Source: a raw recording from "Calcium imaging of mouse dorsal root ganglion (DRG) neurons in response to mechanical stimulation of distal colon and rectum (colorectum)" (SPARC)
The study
The authors record from whole DRGs still connected to the colorectum ex vivo, to characterise how colorectal sensory neurons respond to mechanical and chemical stimuli and where they lie in thoracolumbar and lumbosacral ganglia.

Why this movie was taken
It is one of many recordings (ganglion, stimulus, animal), not chosen for its content, and may be uneventful. It shows the S1 DRG of a female mouse, 21.7 weeks, zymosan group. The stimulus, read from the file name, is mucosal shear (fluid flow along the colorectal lining); onset times are not recorded. VGLUT2 sensory neurons express GCaMP6f (brighter when calcium rises); only a small share serve the colon. Widefield. Top: fluorescence as deposited, reduced in size. Bottom: same field, aligned, each spot's rise over its baseline relative to its surroundings (black none, white 4%), lightly smoothed in space and time; it hides field-wide changes and can light up with movement, focus shifts or debris; rings or crescents are probably dust. 175 frames, 0 to 34.8 s, one in 12 kept, so brief events may be missed. Scale not recorded.

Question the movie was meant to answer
Do any S1 neurons change their calcium signal during colorectal mucosal shear, and if so which and when?

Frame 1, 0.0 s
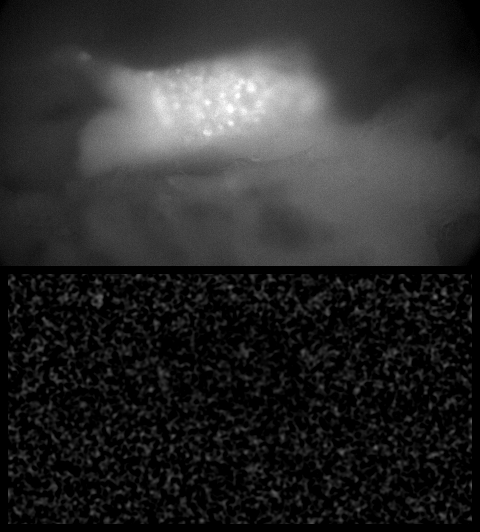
The S1 dorsal root ganglion holds the cell bodies of sensory neurons, each of which sends one axon branch to the periphery and another to the spinal cord. A small share of S1 neurons reach the colorectum, in the mouse mainly through the pelvic nerve. When fluid shears the mucosa, force on their endings, direct or relayed by the epithelium, can open mechanically gated channels and set off action potentials. Spikes that invade the soma open voltage-gated calcium channels, and calcium binding brightens GCaMP6f, so a responding neuron should brighten as a discrete round soma, rising quickly and fading over about a second or more. Zymosan is generally used to sensitise colorectal afferents, so this animal's neurons may have lowered thresholds, though one recording cannot show that.

For now the ganglion looks quiet. Dozens of rounded somata stand out in its central part against a haze of out-of-focus cells and fibres. Their unequal brightness probably reflects differences in GCaMP6f expression, depth and resting calcium, and is not evidence of firing. The change map shows only faint speckle across ganglion and surrounding tissue alike, with no soma-shaped rise. Whether shear has begun is unknown, so this serves as a reference rather than a confirmed pre-stimulus state.

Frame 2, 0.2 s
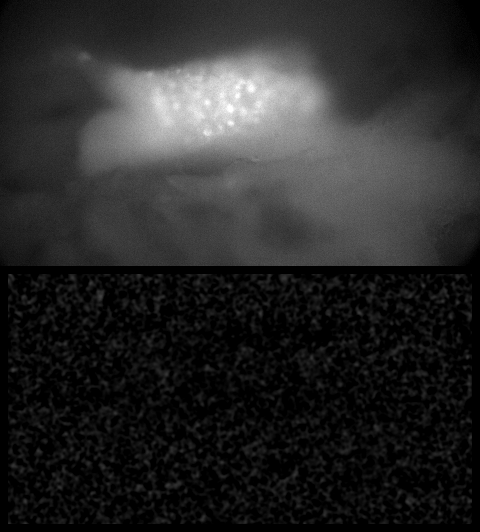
The S1 neurons stay quiet over this first fifth of a second: no soma brightens, and the same cells stand out at the same relative brightness as before. The change map still holds only faint speckle, slightly weaker than at the start and no stronger over the ganglion than over the surrounding tissue, so it reads as camera noise and not as calcium entry.

The interval is long enough to matter a little. In other neurons GCaMP6f rises within tens to a couple of hundred milliseconds of a spike burst, so a strongly firing soma would probably have begun to show. In a mouse colorectum-DRG preparation of this kind, GCaMP6f followed individual action potentials in DRG somata up to about 4 Hz [PMC6513768], so even one spike in a well-focused cell might show, though a dim or deeper, blurred cell could fire unseen. The silence therefore argues against new firing in the clearest cells, but says nothing yet about shear sensitivity, since the flow may not have started.

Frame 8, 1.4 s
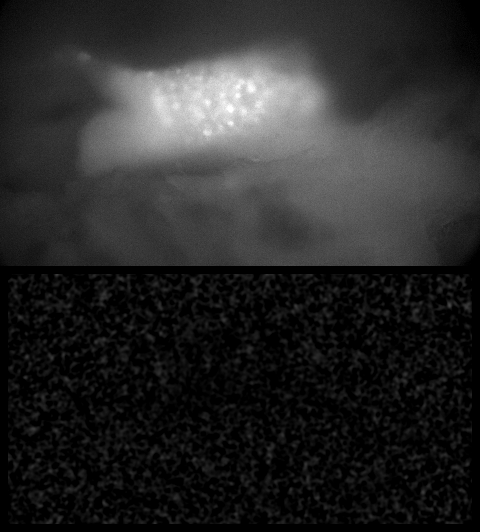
The S1 neurons remain quiet through 1.4 s: no soma brightens and holds that brightness, and the speckle in the change map rearranges from moment to moment without settling on any cell. It is, if anything, fainter over the bright ganglion than over the dim surroundings, as expected of camera and photon noise expressed as a fraction of baseline.

This stretch adds something because GCaMP6f signals in a soma usually outlast a burst by several hundred milliseconds, so a strong burst in an in-focus neuron should have left a fading trace. Inflammation can make some colorectal afferents fire spontaneously, but no such activity is detectable here. Sparse single spikes, or firing in deeper, blurred cells, could still go unseen. With shear onset unknown, the flow may not have begun, or these neurons may simply not serve the stretch of colorectum being sheared.

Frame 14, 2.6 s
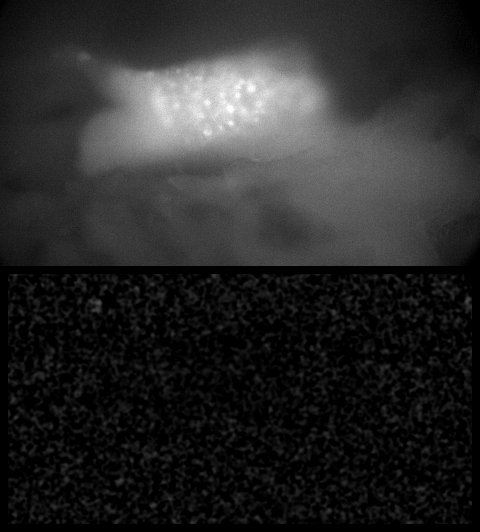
The S1 neurons start no new calcium response through 2.6 s, but one soma at the long edge of the cell-body region is probably still clearing calcium from earlier firing. In the fluorescence itself it begins slightly brighter than it is by 2.6 s and fades over about two seconds, while other resolved somata stay level. That would fit a cell that had spiked shortly before the recording began. The change is small, and the change map does not show it.

The one signal that outlasts the map's flicker lies outside the cell-body region, in the dim background beside the tapered end of the ganglion, where a nerve or root probably joins. It builds from about 1.6 s, is clearest by 2.2 to 2.6 s and shifts slightly. An afferent burst should instead appear as a fixed, soma-sized rise that climbs within a few hundred milliseconds, and no soma is visible at this spot. Drifting debris or slight tissue movement is the likelier cause, exaggerated because a tiny change is a large fraction of a dim baseline. A fainter patch at the far edge of the field is likewise away from the ganglion. Neither indicates that shear has begun.

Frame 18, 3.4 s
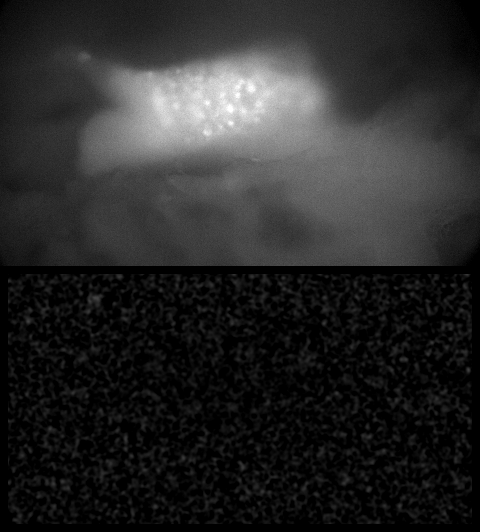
The S1 neurons remain without a detectable calcium response through 3.4 s: the same somata stand out at the same relative brightness, and no soma-sized rise holds its place over the cell-body region. Since calcium clearance and GCaMP6f decay usually take a good fraction of a second, a strong burst in an in-focus neuron should have left a trace in several of these frames.

The signal beside the tapered end persists but behaves less and less like a cell. It is most compact near 2.8 s, then loosens and dims while creeping slightly away from the ganglion. Calcium in a soma or fibre would fade in place, so this favours slowly drifting material or tissue shift over afferent activity. The patch at the far edge has faded, so it was probably noise or an edge effect. Any colorectal afferents here are therefore either unstimulated, not responding, or firing too weakly or too deep to detect.

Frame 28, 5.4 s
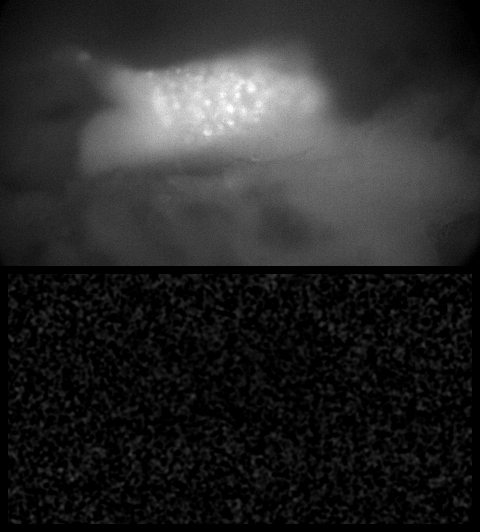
One S1 neuron fires near 4.2 s, giving the first calcium transient of the recording. Its soma lies at the long edge of the cell-body region and brightens in place within 0.2 s, stays up to about 4.6 s and has lost roughly half its rise by 5.0 to 5.4 s. An abrupt rise followed by decay over about a second fits one spike, or a very few, opening voltage-gated calcium channels, after which pumps and buffers clear the calcium. The change map, with its high baseline for this cell, shows only a faint spot at 4.4 to 4.6 s, but in the raw fluorescence the rise far exceeds the scatter of other somata. Movement is unlikely, as its neighbours do not change.

A much smaller brightening begins at 5.4 s near the opposite long edge, too new to judge. The weak signal beside the tapered end flickers near the same place until about 5.0 s and is lost in the speckle by 5.4 s. It did not keep moving away, so the earlier reading of steady drift is weakened. It still fits debris or slight tissue movement better than an afferent. Nothing here dates the start of shear, so the neuron's discharge could be evoked or spontaneous.

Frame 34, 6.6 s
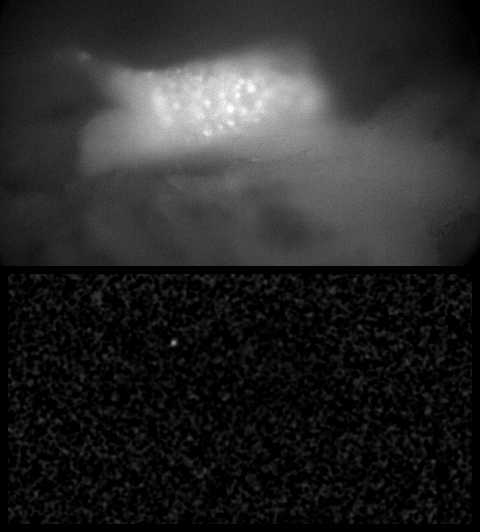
A second S1 neuron has just fired. Its soma, at the margin of the cell-body region nearest the tapered end, is at rest at 5.8 s, at its maximum by 6.0 s and already fading by 6.2 s in the raw fluorescence, without moving; the smoothed change map spreads this rise over 5.8 to 6.2 s. So fast a step followed by steady decay fits one spike, or a very few, opening voltage-gated calcium channels, followed by clearance through pumps and buffering as GCaMP6f releases calcium. Tissue shift or debris would be unlikely to brighten one fixed spot and spare its neighbours.

A third neuron, near the opposite long edge, probably fires weakly at about the same time. Its small, fixed, soma-sized signal rises at 5.4 s, dips, rises again at 6.0 s and then fades, as two isolated spikes in a blurred or dim cell would. Its second rise coincides with the second neuron's to within a fifth of a second. Shared drive from the colorectum could do this, but so could chance. The neuron that fired near 4.2 s has meanwhile returned to rest. Without an onset time, none of this firing can be tied to shear.

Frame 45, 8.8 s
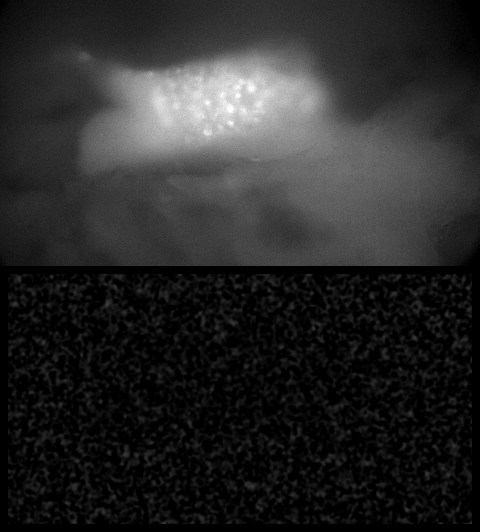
The neuron near the tapered end has returned to rest. Its signal fades in place, clear at 6.6 s, weaker at 7.0 s, barely above the speckle at 7.4 s and lost by about 7.6 to 7.8 s, so the transient lasted some 1.6 to 1.8 s, no more than 0.2 s of it rising. The decay, with a time constant of about 0.8 s, resembles that of the long-edge neuron after its discharge near 4.2 s, which strengthens the reading of one spike or a very few, after which the soma probably pumped out and sequestered its calcium. Ongoing firing would have held the signal up or restarted it, and neither is seen through 8.8 s.

The small signal of the third neuron also dies away, and no further soma joins in. Single brief events could come from rapidly adapting afferents responding to a change in flow, or from spontaneous discharge; a repeat tied to the stimulus would be needed to tell them apart. A weak patch beside the tapered end returns around 7.2 to 8.2 s, but nearly two soma widths from where it lay in the first 5 s, which favours something that moves over a fixed cell.

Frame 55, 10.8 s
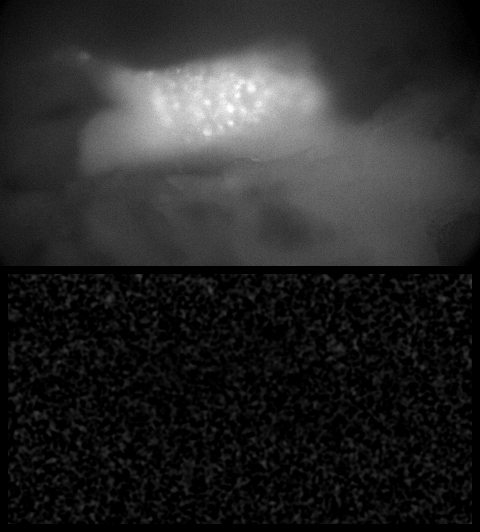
The long-edge neuron fires again near 10.2 s, ending about four seconds of silence in the ganglion. The discharge comes from the soma that fired near 4.2 s and nearly copies it: calcium steps up within 0.2 s by about the same amount, then loses roughly a third of the rise by 10.8 s. Two steps of matching size suggest a unitary event, probably one spike or a fixed small group of spikes. The change map shows only a faint spot at 10.4 s because its baseline for this cell is high, but the soma is clearly brighter in the raw fluorescence while its neighbours are unchanged.

A repeat six seconds after the first could mean low-rate spontaneous firing, or a colorectal afferent near threshold; without stimulus times the two look alike. The tapered-end neuron does not repeat. The patch beside the tapered end brightens once more, clearest at 9.0 to 9.6 s and close to the speckle afterward, staying where it lay at 7.2 to 8.2 s. No soma is visible there, so small movement of material or of the nearby nerve or root remains the likelier source.

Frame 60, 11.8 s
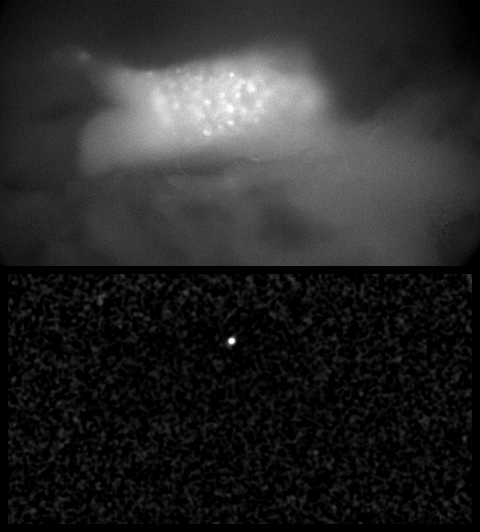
The long-edge neuron now fires faster than it can clear calcium. It is still partly loaded from its discharge near 10.2 s when its soma steps up again at 11.0 s and once more at 11.4 s, by amounts similar to the isolated steps near 4.2 and 10.2 s. The change map therefore climbs from a faint spot at 10.8 to 11.0 s to its ceiling at 11.4 to 11.8 s, and the soma stands out in the raw fluorescence, as a calcium rise in a well-focused cell should. Steps that stack in this way suggest individual spikes, or small groups of them, a few tenths of a second apart, each adding calcium through voltage-gated channels to what remained from the last.

The signal therefore builds from a rising rate and not from one explosive burst, and is about two and a half times a single step by 11.6 s. Neighbouring somata stay quiet, which argues against movement or a focus change. A rate that climbs over a second or two would suit a colorectal afferent recruited by shear, but the same cell was already firing sparsely, so a shift in spontaneous firing remains possible.

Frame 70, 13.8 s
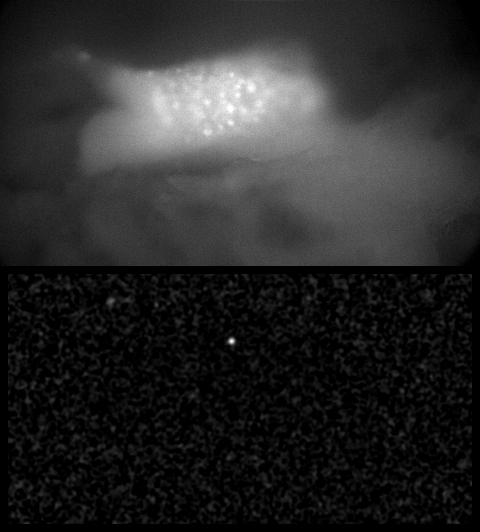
The long-edge neuron is now clearing its calcium, slowly and in place. Its signal is largest near 11.6 s, eases by about a fifth by 12.8 s, recovers slightly at 13.0 s and is down to about two thirds of its peak by 13.8 s. The map stays at its ceiling until about 13.6 s and hides this shape, but the raw fluorescence shows it.

The decline is about three times slower than after the isolated discharge near 4.2 s. Sparse further spikes, such as the one probably behind the recovery at 13.0 s, would slow it by topping up calcium. A larger load that fills buffers and engages mitochondria could slow it too, and the two can act together. The cell has therefore probably dropped from rapid to low-rate firing.

No other soma gives a clear response, so the activity stays confined to single cells, and its link to shear is still unproven. The weak patch beside the tapered end returns at 13.4 to 13.8 s, out of step with this neuron.

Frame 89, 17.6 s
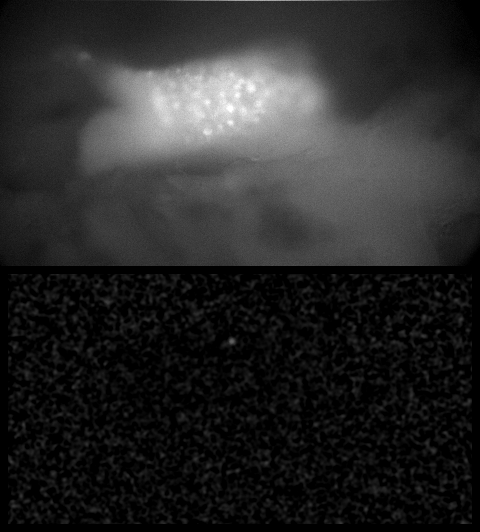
The long-edge neuron fires again before it has finished clearing calcium. Its signal declines to about half its peak at 15.0 s, steps up within 0.2 s at 15.2 s, tops out near 15.6 s, then falls in place to about half that height again by 17.6 s. Clearance alone cannot reverse a decline, so new spikes probably reopened voltage-gated calcium channels, adding calcium to what remained. The step at 15.2 s is only slightly smaller than the isolated ones near 4.2 and 10.2 s, so one spike or a very few may account for it, with perhaps another shortly after.

This renewed discharge lifts calcium less than the stacked discharges near 11 s, probably because fewer spikes were involved. The fall afterward is smooth and takes nearly three seconds to run most of its course, slower than after an isolated event. Repeated discharge could reflect continuing or fluctuating shear, or spontaneous firing in a sensitised afferent. No other soma joins in, and the weak patch beside the tapered end flickers independently.

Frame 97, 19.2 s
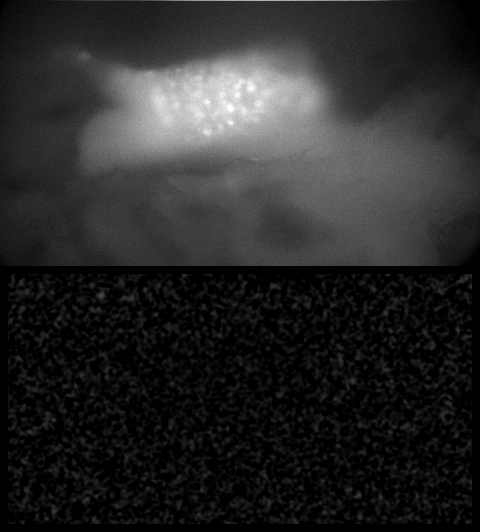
The long-edge neuron keeps clearing calcium without firing again, but does not quite reach rest. Its signal, still about half its last peak at 17.6 s, falls smoothly to roughly a quarter of the cell's largest rise by 19.2 s. The change map loses it from about 18.6 s, but its baseline for this cell is high. In the raw fluorescence the soma remains brighter than it was between 7 and 10 s, while other resolved somata have not changed. The cell has therefore carried raised calcium for about 9 s since it fired at 10.2 s.

A smooth fall without a rebound means spiking has stopped or become too sparse to detect, with extrusion and buffering left to finish the job. The approach to rest argues against injury-related calcium overload. If shear is still flowing, this neuron has adapted or fallen below threshold. If the flow has stopped, the silence could simply mark its end, and a pause in spontaneous firing would look the same. No other soma becomes active. The patch beside the tapered end flickers weakly again at 18.4 to 18.6 s and at 19.2 s, still without a visible soma.

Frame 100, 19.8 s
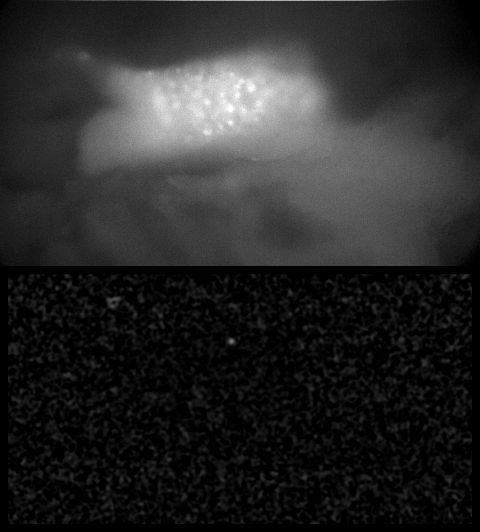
The long-edge neuron fires again at about 19.4 to 19.6 s, after some four seconds without a new discharge. The soma is exactly the one active at 4.2, 10.2, 11 and 15.2 s, so firing is recurring in one cell and not spreading to a new one. Its calcium had not fully cleared, and the signal begins to lift at 19.4 s, jumps by 19.6 s and is already falling by 19.8 s. The rise, complete within about 0.4 s and close in size to the cell's earlier isolated steps, fits one spike or a very few opening voltage-gated calcium channels. A focus change or tissue shift should have altered neighbouring somata too, and they stay dark.

The discharge at 15.2 s and this one lie a little over four seconds apart, as do the start of the strong rise at 11.0 s and the discharge at 15.2 s. Such spacing could come from a slow rhythm in the cell or from slow mechanical drive, but it proves neither without a stimulus time. The patch beside the tapered end reappears at 19.8 s, after the soma has already brightened, so it still looks unrelated.

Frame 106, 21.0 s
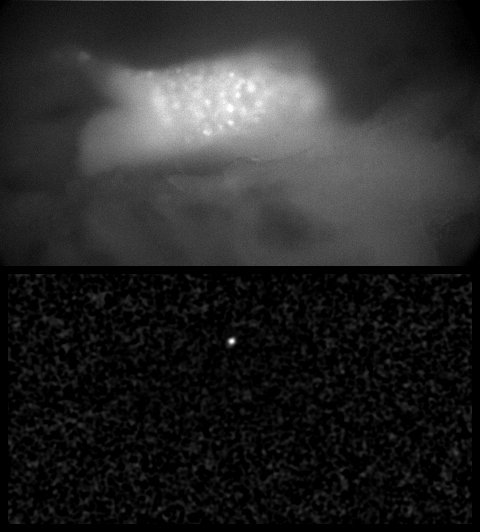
The long-edge neuron fires twice in quick succession, and the second discharge leaves more calcium in the soma. The transient from 19.6 s fades in place to about half its height by 20.4 to 20.6 s without returning to rest, although the change map nearly loses it. The signal then steps up at 20.8 s and again by 21.0 s, reaching the map's ceiling. The larger size comes from stacking: a new spike or two within 0.2 to 0.4 s, added to calcium left from the first discharge, lets the soma rise above what a single event produces.

This grouped firing about a second apart could reflect an afferent answering fluctuating shear, or spontaneous firing in a sensitised cell. Neighbouring somata stay dark, so activity remains confined to one neuron for now. The patch beside the tapered end fades by 20.6 s while this soma rises, which supports its being unrelated.

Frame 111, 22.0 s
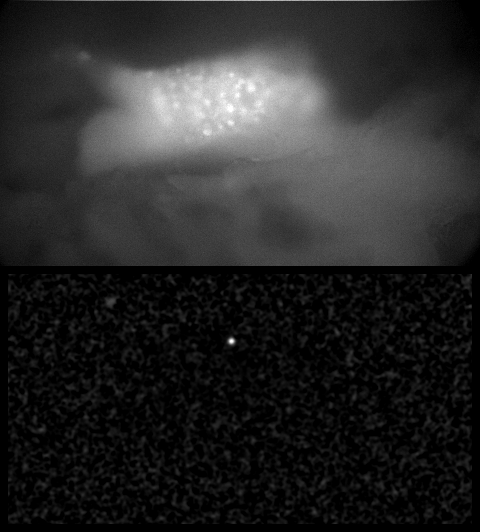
The long-edge neuron keeps its calcium high for the whole second, probably with the help of at least one more spike. Its soma stays fixed and near the map's ceiling from 21.0 to 22.0 s. In the raw fluorescence it eases slightly by 21.4 s, rises again at 21.6 s and is falling by 22.0 s. Clearance alone would have lowered it steadily, so a small addition at 21.6 s is the better reading, though this step is smaller than the cell's isolated ones. The plateau is then a balance between sparse new calcium entry and removal, and not a single huge burst whose decay is hidden.

The move from an isolated discharge at 19.6 s to closely spaced ones could reflect growing force on a colorectal ending, or rising excitability in a sensitised cell. Neighbouring somata stay dark, so there is no sign of wider recruitment. The patch beside the tapered end returns at 21.6 s, well after this neuron fired, and remains unexplained.

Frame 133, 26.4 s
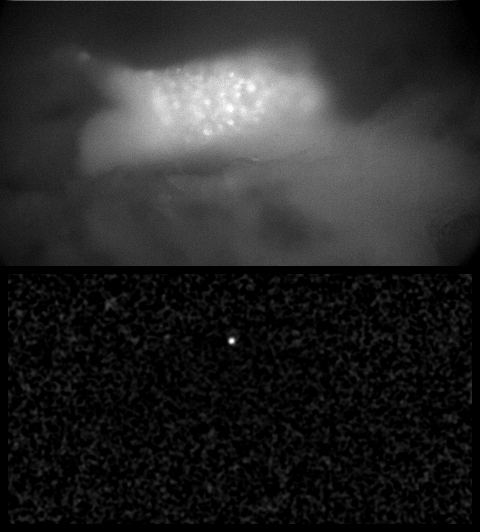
The long-edge neuron clears about half its calcium and then fires again. Its soma falls steadily from 22.0 s to 24.0 s, leaving well over a third of the cell's largest signal, although the change map drops much lower. It then steps up at 24.2 s and again at 24.8 s and stays near the map's ceiling through 26.4 s, highest at 25.4 to 25.8 s and easing after that. Two steps and a slow rise again point to several separate spikes whose calcium stacks. Grouped discharges have now begun about 4 to 5 s apart since 11 s, which could be intrinsic to a sensitised afferent or imposed by fluctuating flow or slow colonic movement, if the neuron serves the colon.

A second neuron joins in briefly. The soma near the opposite long edge that brightened weakly at 5.4 to 6.4 s does so again in exactly the same place, appearing at 23.6 s, maximal at 23.8 to 24.0 s and gone by about 25 s. A fixed site, a fast rise and a slower fall, repeated, make this a real if weak discharge, probably one or two spikes in a blurred or deeper cell. It starts about half a second before the long-edge neuron's step, so a shared drive is possible but unproven.

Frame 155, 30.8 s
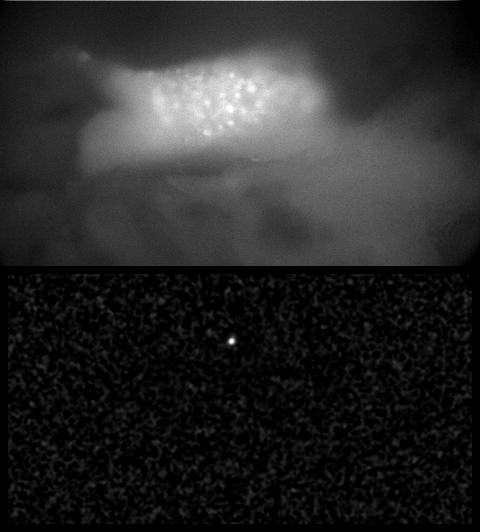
The long-edge neuron ends a long active spell, clears only part of its calcium and fires again. The signal is not a flat plateau: it rises slightly at 26.6 to 26.8 s, dips by 27.4 s and rises again at 27.6 to 27.8 s, so spikes probably kept topping up the soma. It then falls steadily to about half that height by 29.6 s. A new step at 29.8 s starts a climb to near the previous height by 30.6 to 30.8 s, gradual enough to suggest several spikes over about a second. The fall after 27.8 s is slow, like this cell's earlier declines after repeated firing.

This group starts more than 5 s after the one at 24.2 s, so the spacing of roughly 4 s was not a fixed rhythm. Irregular, recurring discharge could come from uneven force on a colorectal ending or from spontaneous firing in a sensitised afferent. No other soma holds a signal, and the patch beside the tapered end appears at 28.6 s as this soma falls and at 30.0 s as it rises, so the two still look unrelated.

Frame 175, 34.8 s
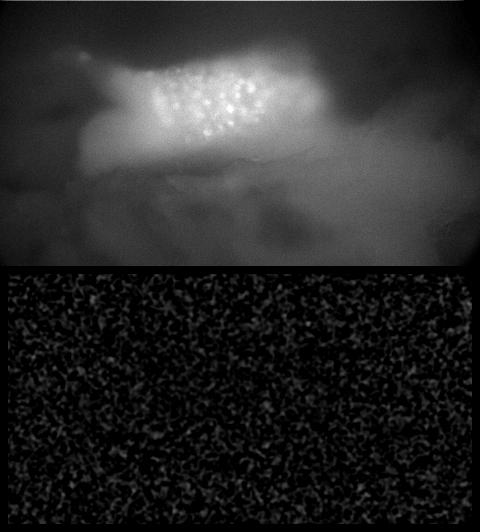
The long-edge neuron discharges once more and is still clearing calcium when the recording ends. Its soma falls by over a third from 30.8 to 31.8 s, rises again at 32.0 to 32.2 s, and then declines without a break to 34.8 s. The rebound shows that more spikes arrived, because clearance cannot reverse itself. The change map loses the cell by about 34.2 s, but in the raw fluorescence about a quarter of its largest rise remains at 34.8 s, while other resolved somata are unchanged. The stronger speckle at 34.8 s covers the whole field, probably because smoothing has fewer frames at the end, so it is not recruitment.

Across the movie, three S1 neurons changed their calcium: the long-edge neuron, sparsely at 4.2 and 10.2 s and repeatedly from 11 s; the tapered-end neuron, once at 6.0 s; and a weak cell near the opposite long edge, at 5.4 to 6.4 s and again near 24 s. The other resolved somata showed no convincing response. Such sparse activity fits a few colorectal afferents driven by shear, but spontaneous firing remains equally open without stimulus times or an unstimulated control.

